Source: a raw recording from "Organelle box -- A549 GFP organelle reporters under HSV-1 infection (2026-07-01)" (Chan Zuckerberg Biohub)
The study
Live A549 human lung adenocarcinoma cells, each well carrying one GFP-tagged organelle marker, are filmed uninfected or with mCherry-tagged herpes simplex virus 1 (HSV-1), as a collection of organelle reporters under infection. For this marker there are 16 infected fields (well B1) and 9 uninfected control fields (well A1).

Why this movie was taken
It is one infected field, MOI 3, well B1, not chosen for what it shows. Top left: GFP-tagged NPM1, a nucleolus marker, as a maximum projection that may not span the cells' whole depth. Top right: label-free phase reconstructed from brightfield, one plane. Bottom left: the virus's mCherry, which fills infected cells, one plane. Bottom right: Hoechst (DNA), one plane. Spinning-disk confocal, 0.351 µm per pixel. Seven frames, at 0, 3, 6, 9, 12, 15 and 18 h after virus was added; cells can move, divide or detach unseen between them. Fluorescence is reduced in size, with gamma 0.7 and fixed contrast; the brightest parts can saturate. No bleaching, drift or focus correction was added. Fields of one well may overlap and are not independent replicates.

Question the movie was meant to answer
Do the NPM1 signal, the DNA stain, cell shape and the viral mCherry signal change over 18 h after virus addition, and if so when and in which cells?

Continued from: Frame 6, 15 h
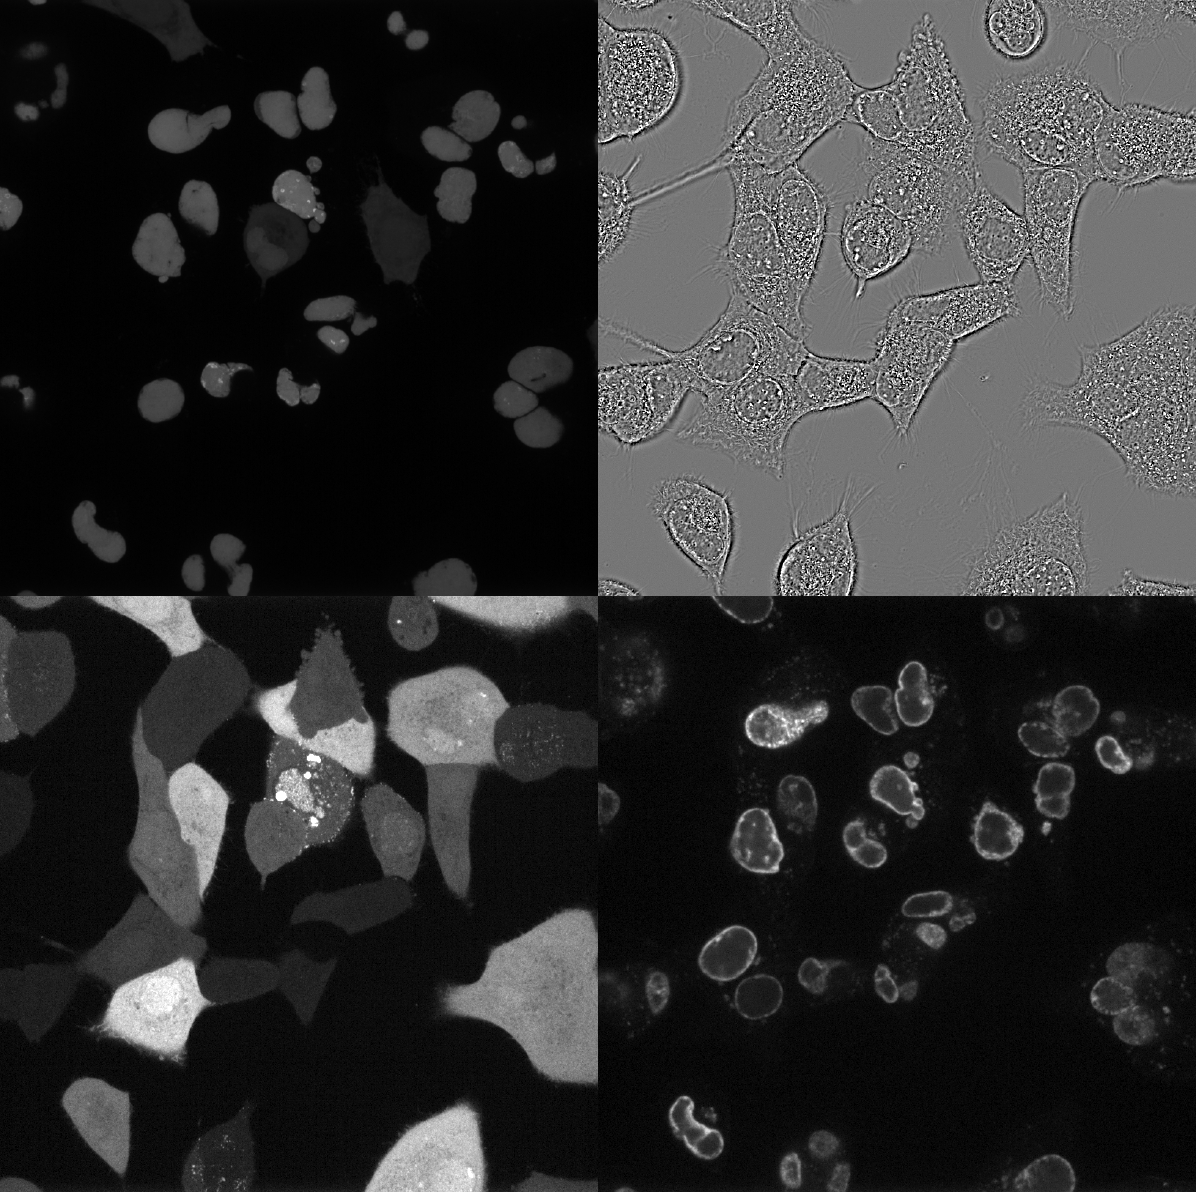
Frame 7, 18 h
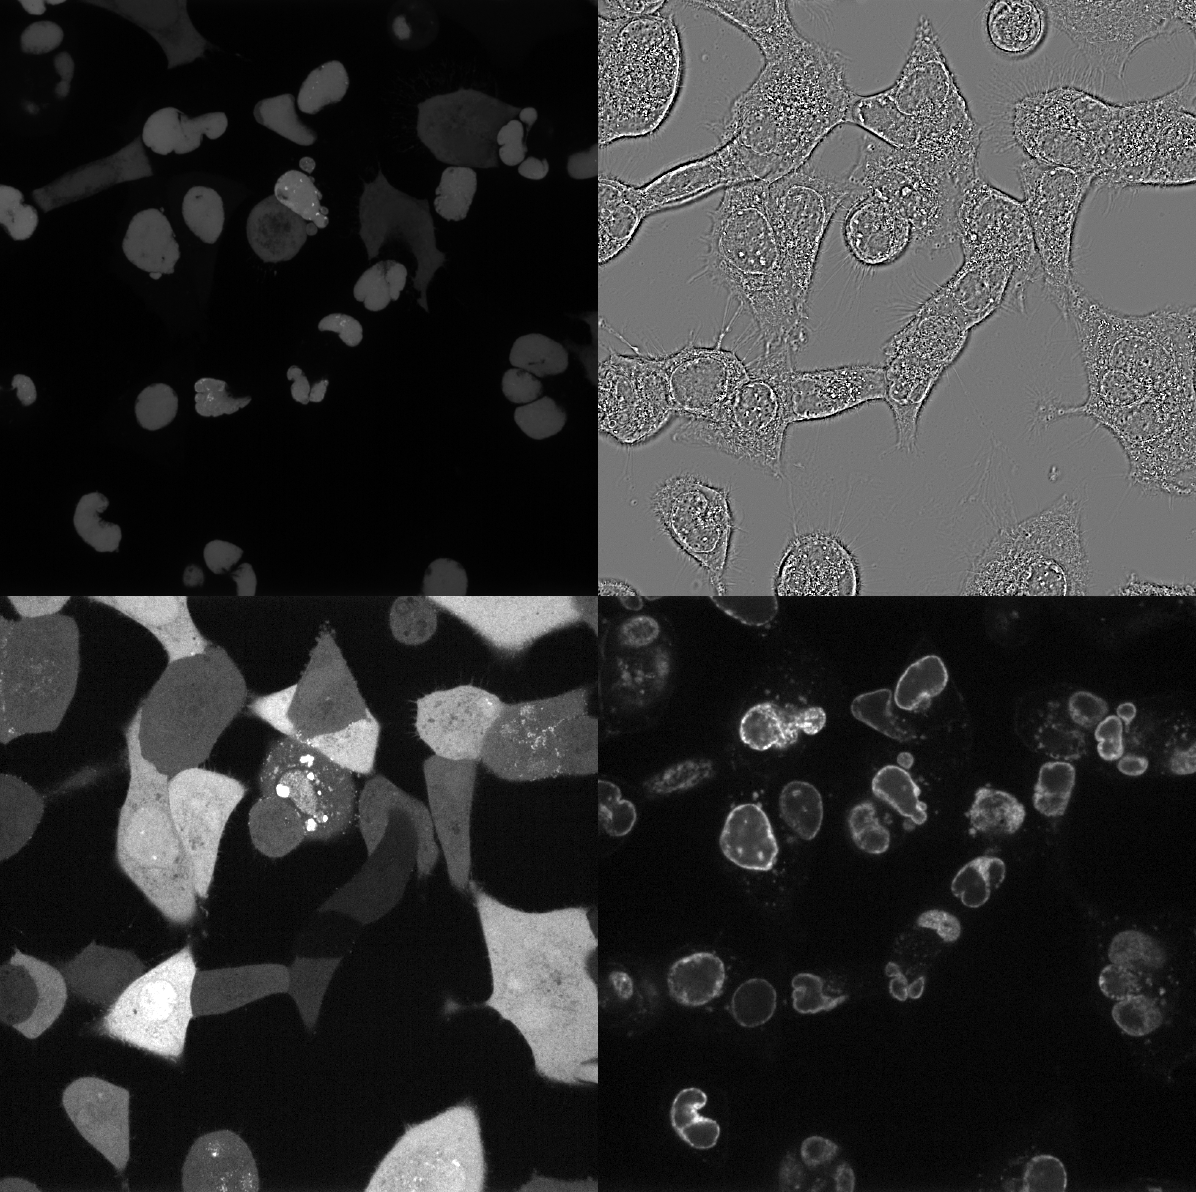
Late infection is now breaking down nuclear compartments in more cells, after nucleolar loss. The mCherry-bright cell at upper right held NPM1 in two nuclei at 15 h; now NPM1 fills its contracted body, though one Hoechst rim remains. The partly leaking cell beside the blebbed nucleus has rounded fully, with NPM1 nearly even throughout and ragged DNA. Both fit loss of the nuclear permeability barrier rather than mitosis, since neither shows condensed chromosomes. Uninfected cells also spread NPM1 through the whole cell, but in the cases seen they were dividing or just divided, or lacked a clear nucleus.

An elongated left-hand cell also has whole-cell NPM1, but relatively little mCherry and mottled DNA without a clear rim. It cannot be traced securely, so infection-driven leakage is uncertain.

Most other nuclei retain evenly dispersed NPM1, including the right-hand trio and the very bright lower-left cell, so strong viral expression does not itself predict leakage. The last mCherry-negative cell now shows a trace of mCherry; its DNA still fills the nucleus and its NPM1 clusters have shrunk. mCherry continues rising in several late-positive cells. A bottom cell has rounded, but most remain attached. NPM1 is now nearly even in over 90% of NPM1-positive nuclei, whereas uninfected cells at 18 h keep bright nucleoli and form a nearly closed layer, so the late nucleolar loss goes with infection.

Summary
HSV-1 converts the A549 nucleus from making ribosomes to making virus. At 0 h, NPM1 marks dense, irregular nucleoli, and some cells are probably leaving mitosis. By 3 h many nucleoli are ragged, before viral mCherry is detectable, while uninfected nucleoli stay smooth and bright. At 6 h faint mCherry appears in about half a dozen cells, and Hoechst-stained chromatin begins to form rims around dim interiors, as expected if viral replication compartments push it outward. By 9 h more than a dozen cells express mCherry and many nuclei are hollowed. Cells have retracted, opening gaps in the layer.

From 12 to 15 h mCherry strengthens and reaches nearly every cell, while most remaining NPM1 clusters shrink or disappear. NPM1 mostly becomes even within the nucleus, so its nucleolar retention fails before the nuclear barrier does. From 12 h, a minority of cells also leak NPM1 into the cytoplasm, one passing from partial at 12 h to complete at 15 h. At 18 h more do, though most cells remain attached.

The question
Largely answered. All four readouts change. NPM1 loosens by 3 h and is nearly even in about 80% of NPM1-positive nuclei by 15 h and over 90% by 18 h; DNA margination and mCherry appear at 6 h and spread by 9 h; retraction is clear at 6–9 h. The order varies between cells: some mCherry-positive cells keep NPM1 clusters at 9 h, while others disperse NPM1 or rearrange DNA before mCherry shows. The last cell to turn positive keeps clusters and a DNA-filled nucleus longest. In three uninfected fields nucleoli stay bright to 18 h, mCherry stays at background, chromatin keeps filling the nuclei and cells multiply and close their gaps; two other infected fields repeat the early nucleolar loss. The changes therefore go with infection rather than with imaging. One infected and one uninfected well cannot exclude an effect of the inoculum at 3 h, and three-hour gaps limit tracking.

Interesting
1. NPM1 fills the whole cell in one cell at 12 h and several by 18 h, yet the very bright lower-left cell retains it in the nucleus. Nuclear barrier failure may depend on more than viral expression level. The first to fail had nuclear blebs at 0 h, but its more strongly blebbed neighbour kept its NPM1 in, so blebs alone do not predict failure. Confidence: high for redistribution, moderate for leakage. Test: film an inert NLS-tagged reporter with a lamin marker, more frequently.

2. Three right-hand nuclei within one mCherry-filled outline differ at 9–12 h: one keeps NPM1 clusters longer. If they share cytoplasm, each nucleus may progress independently, perhaps according to its viral genome load. Confidence: low, because fusion is unproven. Test: a membrane marker, photobleaching across the outline, and viral DNA labelling.

3. The cell with the most blebbed nucleus at 0 h concentrates mCherry from 6 h as specks and by 9 h as nuclear grains, clumps that mostly sit on its blebs or micronuclei, and dots along a neighbour's border. A few other cells gain dots at 12–15 h. These could be reporter aggregates or virus assembly and spread. Confidence: high for the puncta and for their position on the blebs, low for their meaning. Test: capsid and glycoprotein staining, or correlative electron microscopy.

